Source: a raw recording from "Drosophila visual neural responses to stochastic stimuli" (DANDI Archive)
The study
The authors image neurons of the motion-detection circuit in the optic lobe of living fruit flies during visual stimulation. They alter ion channel expression in single cell types to ask how the timing of excitatory and inhibitory inputs to the direction-selective T4 (light edges) and T5 (dark edges) cells relates to speed tuning.

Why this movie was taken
It is one recording of many, collected to measure the responses of individual cell types with normal or altered channels; nobody chose it for what it shows. The female fly overexpresses the potassium channel slowpoke in Mi1, an excitatory medulla input to T4. Mi1 neurons carry GCaMP6f (brighter when calcium rises), imaged by two-photon at 930 nm. One greyscale fluorescence panel; no structures are labelled. The clip is a 59.69 s excerpt (raw frames 1265-2044 of 10105), 4 raw frames averaged per movie frame, about 0.31 s each at the stated 13 Hz (a series header says 3 Hz, taken as an error). What was shown during the clip is not stored. Frames appear already motion-corrected, so black margins and jumps may occur; stripes or uniform flicker are probably stray stimulus light. 1 px smoothing, fixed contrast, enlarged 2x; scale unknown, orientation possibly rotated or mirrored; no bleaching correction.

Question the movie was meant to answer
Does calcium fluorescence in these Mi1 neurons change over time during the session, and if so where and with what time course?

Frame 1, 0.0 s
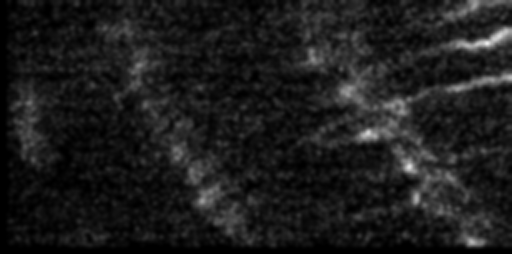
The Mi1 neurons form a repeating columnar array across the medulla, about one per column, and carry brightness signals from the eye toward the motion detectors. From other work, each Mi1 cell body lies outside the neuropil and sends a fibre inward that arborises in layers M1, M5 and M9-10. L1, a glutamatergic lamina neuron, inhibits Mi1. Light hyperpolarises L1 and relieves that inhibition, so Mi1 depolarises, calcium enters, and its terminals release acetylcholine onto T4 dendrites in M10.

Here Mi1 also overexpresses slowpoke, a potassium channel opened by depolarisation and calcium. Extra channels might repolarise the cells sooner and shorten their responses, shifting T4's speed tuning; one recording without a control cannot show that.

GCaMP6f fills three bands of arbors. Smooth fibres join the band nearest them, so it is probably M1, with M5 next and M9-10 the short band farthest from the fibres. Clumps along the bands probably correspond to the arbors of individual columns.

The fibres and scattered M1 spots are brightest and the two deeper bands dim, but this could reflect indicator amount, fibre thickness or focal plane as easily as calcium. This frame therefore gives only a starting level; activity can be judged only by change.

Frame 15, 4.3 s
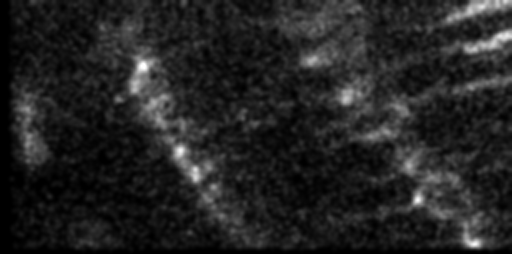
Individual Mi1 columns do not change together. In M1, one column's arbor brightens by 1.5-1.8 s. Its looped neighbour, with the thin process running inward from it, then rises sharply and is brightest at 3.1-4.0 s without losing its outline; both are dimmer by 4.3 s. Staggered calcium entry would fit, since each Mi1 follows light at its own point in visual space, and GCaMP6f can rise and fall within such intervals.

As these columns fall, another group rises. M5 is faint at 3.7 s, then brightens in beads along most of its outer part within about 0.6 s, together with the M1 arbors nearest the outer fibres and two of the fibres themselves. A rise shared by several compartments suggests calcium entering whole cells, and the M1 arbors that fade lie in other columns, so no neuron need have its M1 and M5 arbors doing opposite things. The third fibre fades for a single frame, so a small focal shift may add to the change. M9-10 is about a third brighter at 3.1-4.3 s than at the start, but this cannot be assigned to either group. A visual response is plausible, not yet established.

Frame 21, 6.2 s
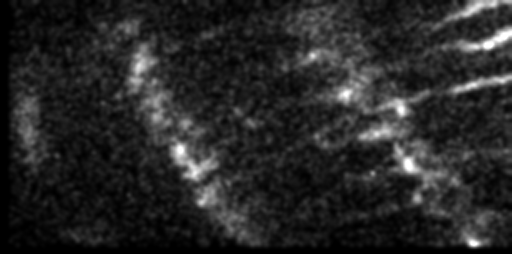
The Mi1 columns that rose at 4.3 s now hold their signal. M5 stays beaded and well over half above its level at 3.7 s, and the M1 arbors nearest the outer fibres stay about twice as bright as before. Light that keeps L1 inhibition relieved would hold these cells depolarised and their calcium raised; a single brief pulse would already be decaying.

Movement still adds to single frames. The fibre that had faded at 4.3 s is bright again by 4.6 s and by 4.9 s can be followed into an M1 arbor, which supports the reading that these fibres enter through M1. At 5.8 s a short stretch of it goes dark while both sides stay bright, and calcium would hardly spare one stretch of a neurite. The tissue also shifts sideways for about a second from 4.6 s, but the M5 signal outlasts that shift.

Farther along M1, the arbor before the loop recovers from about 5.2 s and is brighter at 6.2 s, while the looped column stays low. M9-10, where Mi1 contacts T4, shows no further rise.

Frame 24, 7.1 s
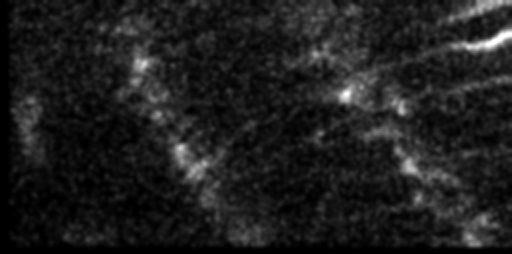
Mi1 signal now falls in several compartments at once, but unequally. The fibre that had returned at 4.6 s is still strong at 6.5 s, then drops to about half by 6.8 s and stays low; the M1 arbor it joins and the one beside it dim too. M5 loses most in the part farther along the array, in step with that fibre, which suggests that this stretch of M5 belongs to the same columns. A shared fall in calcium could do this: when light dims, L1 should inhibit Mi1 again, and GCaMP6f can decay this quickly.

The other columns lose less. M5's main bead and the outermost M1 arbor remain well above their level at 3.7 s, and the middle fibre stays bright and can be traced faintly inward to M1, so the response there is weakened, not over. Over the same frames a thin neurite emerges between M1 and M5 and the outermost fibre becomes hazier, so a small change of focal plane may contribute. M9-10 dims slightly, and a change in calcium at the T4 contacts is not established.

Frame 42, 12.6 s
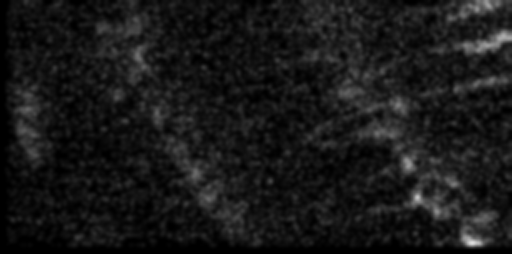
Mi1 columns trade places again. M5 and the M1 arbors nearest the outer fibres stay moderately bright until about 9 s, roughly 5 s after they rose, then sink to a low level. Calcium leaving once L1 inhibition returns would fit, and the near-repeat of the arrangement at 3-4 s, with one group low while the other is high, is harder to blame on focus alone.

Farther along M1, one arbor strengthens by 9.5 s, is bright for most of 10.5-12.0 s and drops by 12.6 s; the next arbor, with its loop, peaks later at 11.7-12.0 s. A light increment reaching adjacent points in visual space could do this by relieving L1 inhibition column by column. Both keep their places, which favours calcium, although the loop sharpened as it brightened, so focus may contribute.

M9-10 is about a fifth brighter at 9.5-12.0 s than before and falls back by 12.6 s. It therefore goes with the M1 columns farther along and not with M5, but the change is small and does not establish calcium entry at the T4 contacts. The fibre that dropped at 6.8 s recovers partly before sinking again.

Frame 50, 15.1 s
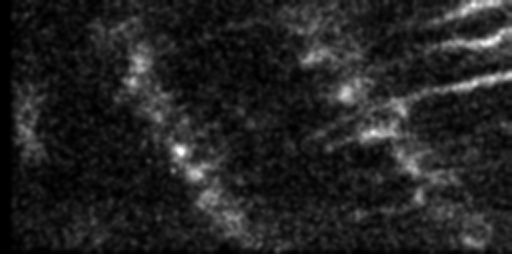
The Mi1 columns near the entering fibres switch on again, about 10 s after their rise at 4.3 s. Their fibres and an M1 spot farther along first recover, between 13.5 and 13.8 s, from a dip that had dimmed much of the field. From 14.5 s the main M5 beads climb, and by 15.1 s the outermost M1 arbors, the fibres and M5 along most of its length are strong, with M5 about twice its level at 13.5 s. Light relieving L1 inhibition would depolarise these cells and admit calcium into M1, M5 and the fibres together.

The M1 spot farther along, brightest at 13.8-14.2 s, dims as they rise. The same exchange between the same two groups occurred at 4.3 s, so a repeated visual stimulus is plausible, though two rises cannot prove a cycle. The tissue shifts sideways for about a second at each rise, so the brain probably moves then, but last time the signal stayed up for seconds after that shift ended.

M9-10 shows no clear rise, leaving calcium at the T4 contacts unproven. M5's recovery shows that its earlier fade was not permanent bleaching.

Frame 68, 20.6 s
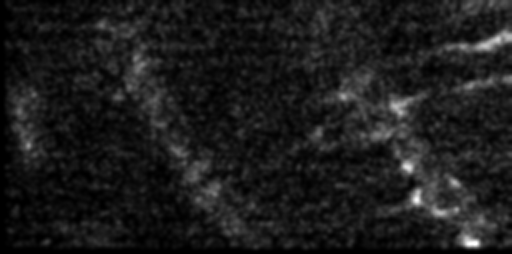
The Mi1 columns near the entering fibres hold their second rise until about 19 s, then let it go column by column. M5, three neighbouring M1 arbors and the fibres stay strong from 15 to 18.8 s, close to the duration of the first response. Light relieving L1 inhibition could keep calcium entering both layers for that long, and these arbors keep their places while bright.

The decline is staggered. The main M5 beads and the outermost M1 arbors drop by 19.7 s. The joining fibre, the elongated M1 arbor and the M5 arbor farther along stay bright until about 20.3 s and fade by 20.6 s. Fibre, M1 and M5 falling together suggests that they belong to the same columns, which lose calcium about a second after their neighbours, as if the stimulus left their part of visual space later.

Farther along M1, the looped arbor and nearby spots are clear at 20.6 s, again as the first group falls. At 17.8 s a thin neurite reaching M5 from the M1 side becomes traceable, as expected of a Mi1 axon crossing the layers. M9-10 shows no matching rise, so a response at the T4 contacts remains unproven.

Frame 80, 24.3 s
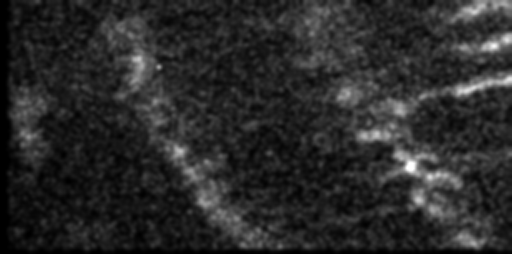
Mi1 columns near the fibres stay low for about 4 s while those farther along M1 are active, and then the roles reverse. The spot before the loop is bright at 21.2-21.8 s and again at 24.0-24.3 s. The looped neighbour is clear at 20.6 s, less so at 21.8 s, and bright at 22.5 s. Calcium entering adjacent columns at different times would fit, since each Mi1 views its own point in space, although the loop's changing outline allows some movement.

By 24.3 s M5 brightens along most of its length, the joining fibre becomes continuous into its M1 arbor, and the outermost M1 arbors begin to rise. This is the third such rise, after those at 4.3 and 14.5 s, so the intervals are close to 10 s each. Such regularity points to an external rhythm, most likely the visual stimulus, driving calcium in these columns through L1.

Background between the layers also lifts at 24.3 s, so a little stray light may add to that frame. M9-10 is slightly brighter then, but so is the background, and calcium entry at the T4 contacts remains unproven.

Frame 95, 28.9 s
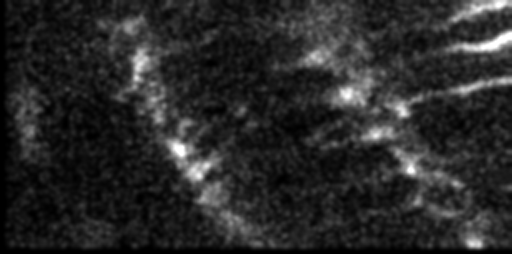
The Mi1 columns near the fibres hold their third rise through most of this interval. M5's main beads, the outermost M1 arbors and the entering fibres are bright from about 25 s to 28.9 s and keep their places. A stimulus that keeps L1 inhibition relieved would hold these cells depolarised and their calcium raised, as it seems to have done from 4.3 and 14.5 s.

Brief dips at 27.1 and 28.3 s dim fibres, M1, M5 and M9-10 in the same single frames. A loss shared by every structure and recovered in the next frame is more likely brain movement or an imaging effect than calcium leaving all the cells. Movement also explains why the middle fibre's inner stretch is traceable at 28.3 s and faint at 28.9 s while the fibre outside it is brighter. A thin fibre farther along shows clearly at 25.5 s and is then lost.

M9-10 does not keep up with this plateau, so T4 input remains unproven. The background between layers falls by 25.2 s, supporting a little stray light at 24.3 s.

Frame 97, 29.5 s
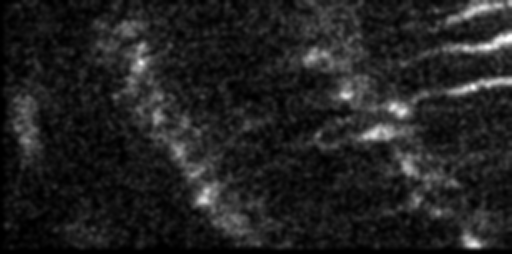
The third high period in the Mi1 columns near the fibres is ending, about 5 s after it began. The two brightest M5 beads fall from 28.9 to 29.5 s, losing nearly half their signal while keeping their places, and the outermost M1 arbors fall with them. Calcium leaving after L1 inhibition returns and the cells repolarise would fit, at a pace GCaMP6f can follow. Extra slowpoke could hasten that repolarisation, but nothing here tests it.

The columns of the joining fibre hold on longer. At 29.5 s that fibre, the M1 arbor it enters, the elongated arbor beside it and the next M5 arbor along are all still bright. The same group outlasted its neighbours near 20 s, so these compartments probably belong to the same columns and lose their drive later. The second bead thins to a streak and the middle fibre's inner stretch reappears, so small movements add to single frames.

M9-10 stays level as M5 falls, so calcium entry at the T4 contacts is not established.

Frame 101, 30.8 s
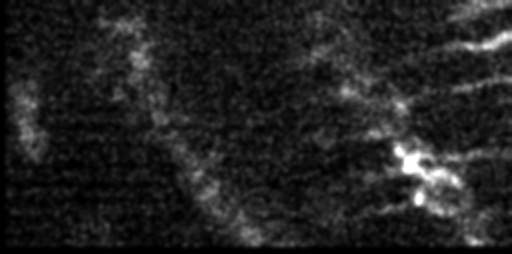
Mi1 arbors in one stretch of M1, farther along the array, brighten sharply, the strongest local rise in these notes. One spot and the outline of the neighbouring loop, probably the looped arbor seen before, strengthen by 30.5 s, and by 30.8 s the whole cluster is bright, its main spot at about twice its level of a second earlier. The main spots keep their places while intensifying over about 0.6 s, and an entering fibre and a thin process running inward brighten with them, as expected if calcium enters one or two whole cells after light relieves L1 inhibition.

The columns near the outer fibres do the opposite. Their M1 arbors and M5 beads reach a low level by 29.8-30.8 s, completing the fall that began at 28.9 s, and the cluster peaks about a second after that fall. The two groups probably view different points in space, or activity in one may suppress the other through surround inhibition, which is a guess.

These columns' M5 arbors probably lie near or beyond the field edge. M9-10 brightens by about a quarter at 30.5 s without a change in background, a modest hint of calcium near the T4 contacts.

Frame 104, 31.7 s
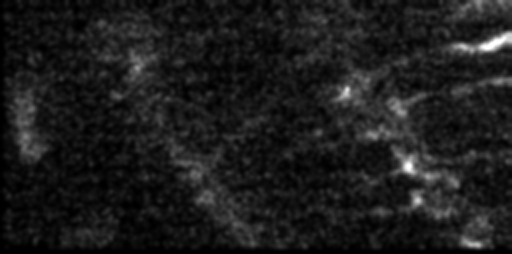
The Mi1 arbors that brightened sharply in M1 now lose that signal while keeping their layout, making this the best candidate so far for a complete local calcium transient. The cluster is only slightly dimmer at 31.1 s, falls most by 31.4 s and is much fainter by 31.7 s, though its two main spots and the loop's upper edge remain recognisable. The rise and fall together take roughly 1.5 s, a pace GCaMP6f can follow. As L1 inhibition returns, Mi1 would repolarise, its calcium channels close and calcium be pumped out; extra slowpoke could hasten this, but nothing here tests it. The entering fibre and inward process fade too, as expected if calcium fell throughout those cells.

M9-10 follows this transient modestly. It is brightest at 31.1 s and has lost about a sixth by 31.7 s, and a similar small rise accompanied the looped column at 3.1-4.0 s. Both cases suggest some calcium near the T4 contacts, but the patch cannot be traced to these columns. M5 stays low, and its slight further loss at 31.7 s is shared by most of the field.

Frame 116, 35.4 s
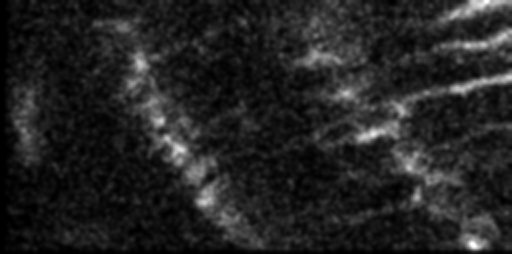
The Mi1 columns near the fibres stay low until 34.2 s and then switch on for the fourth time, again about 10 s after the previous rise. The main M5 beads lead at 34.5 s; the joining fibre, the elongated M1 arbor and M5 farther along follow by 34.8-35.1 s, and all are strong by 35.4 s. M5 is then bright along its length, though below its peaks near 18.5 and 28.9 s. A repeated stimulus that relieves L1 inhibition and lets calcium into whole columns is now the best explanation for this rhythm.

Before the rise, two fibres drop at 32.9 s and recover partly by 33.5 s, but most of the field dims in the same frames, so that loss says little about these cells. Thin neurites, probably Mi1 axons, become traceable between M1 and M5 during the rise; more calcium in them would reveal them, as would a small focal shift. The tissue does shift sideways for about a second, as at earlier rises.

M9-10 recovers only to its usual level and does not share the rise, so T4 input remains unproven.

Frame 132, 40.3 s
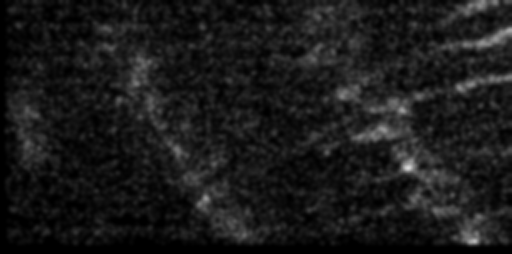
The fourth high period in the Mi1 columns near the fibres runs its course, again for about 5 s. M5, the M1 arbors and the entering fibres stay bright until 39.1 s, with short dips at 37.2 and 38.2 s that most of the field shares. M5 is as high in the last second as in the first. From other work, Mi1's calcium response to a 5 s flash peaks early and settles to a plateau within 2 s (PMC6845231), so a flickering or moving pattern that keeps renewing the drive may suit this response better than steady light, but that is a guess.

The fall is fast. M5's main bead and the outermost M1 arbors lose about a third of their signal between 39.1 and 39.4 s, while the joining fibre and the M1 arbors beside it fade more slowly to 40.3 s. Returning L1 inhibition and calcium clearance could do this; slowpoke might hasten it, but there is no control. The motion-correction margin also widens from 38.8 s, so movement may deepen the loss.

M9-10 brightens modestly at 38.5-39.1 s and dims with M5, so calcium entry at the T4 contacts is plausible but not established.

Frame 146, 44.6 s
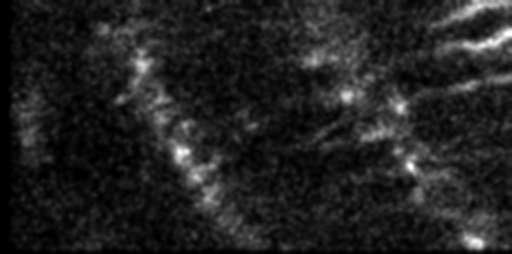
The Mi1 columns near the outer fibres stay mostly low until 44.0 s, then switch on for the fifth time, about 10 s after the last rise. M5 recovers only slightly by 40.9 s. It climbs at 44.3 s in its two main beads and is bright along most of its length by 44.6 s, with the outermost M1 arbors, the middle fibre and the outermost fibre. The beads keep their places, so light relieving L1 inhibition could have admitted calcium into several whole columns within about 0.6 s.

The joining fibre belongs to columns with a different time course. It is bright at 42.8-43.1 s, while M5 and the outer fibres are dim, and is weaker at 44.3-44.6 s as they rise. Neighbouring columns viewing different points could alternate in this way. The spot before the loop is bright at 40.6-40.9 s, again just after the first group fell. The tissue shifts sideways at 44.6 s as at earlier rises, so movement may sharpen or break some outlines.

M9-10 does not join the rise, so calcium entry at the T4 contacts remains unproven.

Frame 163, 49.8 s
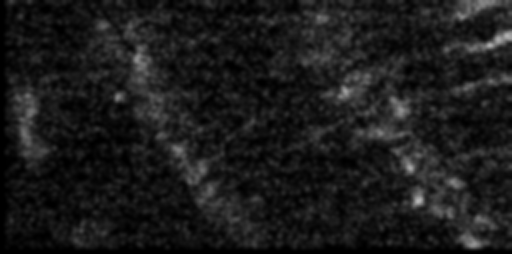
The fifth high period in the Mi1 columns near the fibres lasts until 49.2 s, about 5 s, then ends within about 0.6 s. M5's main bead and the outermost M1 arbors stay strong with small dips, and by 49.8 s M5 is only a faint strand. This matches the earlier endings in duration and speed, so calcium clearance after L1 inhibition returns is now the likelier reading of both this fall and the one near 40 s.

Within the high period the columns still differ. The joining fibre is strong until about 46 s, then fades to half by 48.6 s while the outer fibres and M5 hold, so its columns may have lost their drive earlier this time. A thin neurite, probably an Mi1 axon, joins the outer M5 bead most clearly at 48.0 s and is lost as that bead dims, as expected if both carry the same calcium signal.

M9-10 is modestly brighter at 47.7-49.2 s and loses a little by 49.8 s, so it follows this period only weakly. T4 input remains unproven.

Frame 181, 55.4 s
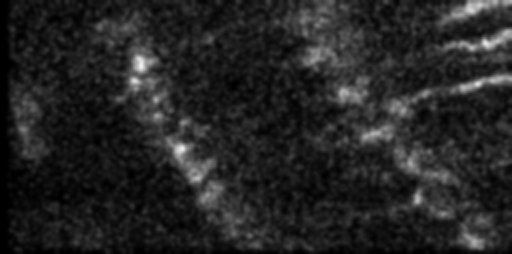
With the Mi1 columns near the fibres in their low period, one M1 arbor just before the loop takes over. Its spot rises from 49.8 s to a peak at 51.1 s, about a second and a half after the other group fell. It stays mostly bright until 53.2 s, falls at 53.5 s, recovers by 54.5 s and is dim at 55.1-55.4 s, without leaving its place. Light relieving L1 inhibition at this column's point in space could admit calcium each time. It dims as the other group returns, as similar spots did at 4.3 and 14.8 s, so the two groups may be driven by opposite phases of one stimulus or linked by surround inhibition.

M5 stays faint until 54.2 s, then rises for the sixth time at 54.5-54.8 s and is bright along its length by 55.4 s, with the outermost M1 arbors and the fibres. The interval is again about 10 s. The dip at 55.1 s dims nearly the whole field as the tissue shifts sideways, so it is probably movement.

M9-10 changes little over the exchange, so calcium entry at the T4 contacts remains unproven.

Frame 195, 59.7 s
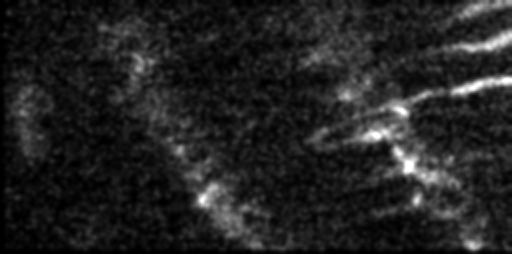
The Mi1 columns near the fibres hold their sixth high period until the last second, then the outer ones fall while their neighbours rise. M5's main bead and the outermost M1 arbors are strong at 59.4 s and lose about a third or more by 59.7 s, roughly 5 s after they rose, as in earlier cycles. The dip at 58.8 s is shared by the whole field.

Between 59.1 and 59.7 s the joining fibre, the M1 arbor it enters, the elongated arbor and the M5 arbor farther along all brighten sharply. A rise shared by fibre, M1 and M5 is what calcium entering one or two whole Mi1 columns should look like after light relieves L1 inhibition. The spot before the loop joins them at 59.7 s. At 56.0 s the joining fibre's inner stretch nearly vanishes while the arbor beyond it is bright, so movement still affects single frames.

M9-10 shows no matching rise. Mi1 fluorescence therefore follows a cycle of about 10 s without steady decline. That regularity makes a visual response likely, but without stimulus timing neither its cause nor input to T4 can be confirmed.

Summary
Mi1 neurons carry brightness signals through the medulla to T4. From other work, light relieves L1's inhibition of Mi1, so Mi1 depolarises, admits calcium and releases acetylcholine onto T4 dendrites in M10. Here GCaMP6f fills entering fibres and three bands of arbors, probably M1, M5 and M9-10.

The main event is a cycle of about 10 s. M5, the M1 arbors nearest the outer fibres and the fibres themselves switch on at about 4.3, 14.5, 24.3, 34.5, 44.3 and 54.5 s, stay high for about 5 s and fall to a low level for about 5 s. Columns farther along M1, around the loop, do not follow; on average they are slightly dimmer when the others are bright and often peak 1-2 s after the others fall, most strongly at 30.2-31.7 s. M9-10 barely follows the cycle.

Brief movement occurs near each rise, but the signal outlasts it and the arbors keep their outlines. Movement therefore explains many single-frame gaps, but probably not the cycle. Effects of extra slowpoke cannot be judged without a control.

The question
Yes, fluorescence changes, mostly in a regular cycle. M5 averages about 60% higher in the high periods; its main beads and the outermost M1 arbors about double. Rises take up to about a second and most falls start within a third of a second. The joining fibre's columns usually fall up to a second after their neighbours. The loop columns add shorter events of about 1-3 s (3.1-4.0, 30.2-31.7, 50.5-53.2 s). M9-10 differs by only a few percent between the high and low periods, with separate rises of about a quarter to a third alongside the loop columns near 3.4 and 31 s. There is no steady decline over six cycles.

Another recording of the same fly shows the same 10 s cycle in the same structures, and another fly with extra slowpoke shows it too, so a repeated visual stimulus driving calcium is the likeliest cause. It remains an inference, because stimulus times are not stored and no calcium-independent label is present.

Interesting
1. M9-10 hardly follows a cycle that is strong in M5. From other work, 5 s flashes raise Mi1 calcium in M1, M5 and M9/10 alike (PMC6845231), so this short patch may belong to columns the stimulus did not drive, or lie partly out of focus. Separate control of calcium in the output arbors is less likely. Confidence is low. Sparse labelling with GCaMP and a red protein, imaged across all layers, would test it.

2. Neighbouring Mi1 columns respond with different timing: the outer group falls first, the joining fibre's columns usually later, and the loop columns then tend to brighten. Their receptive fields may lie at successive points along a moving pattern, or the driven columns may suppress the others through surround inhibition. I am fairly sure of the timing and unsure of the cause. Receptive field mapping with stimulus times would separate these.

3. A hairpin-like process extends inward from M1 (0.0, 29.5 and 59.7 s). On average over the clip a faint neurite continues from its tip toward M5, so it may be two arms of Mi1 processes converging on an axon. Its identity is uncertain; a high-resolution stack of single labelled cells would show which.

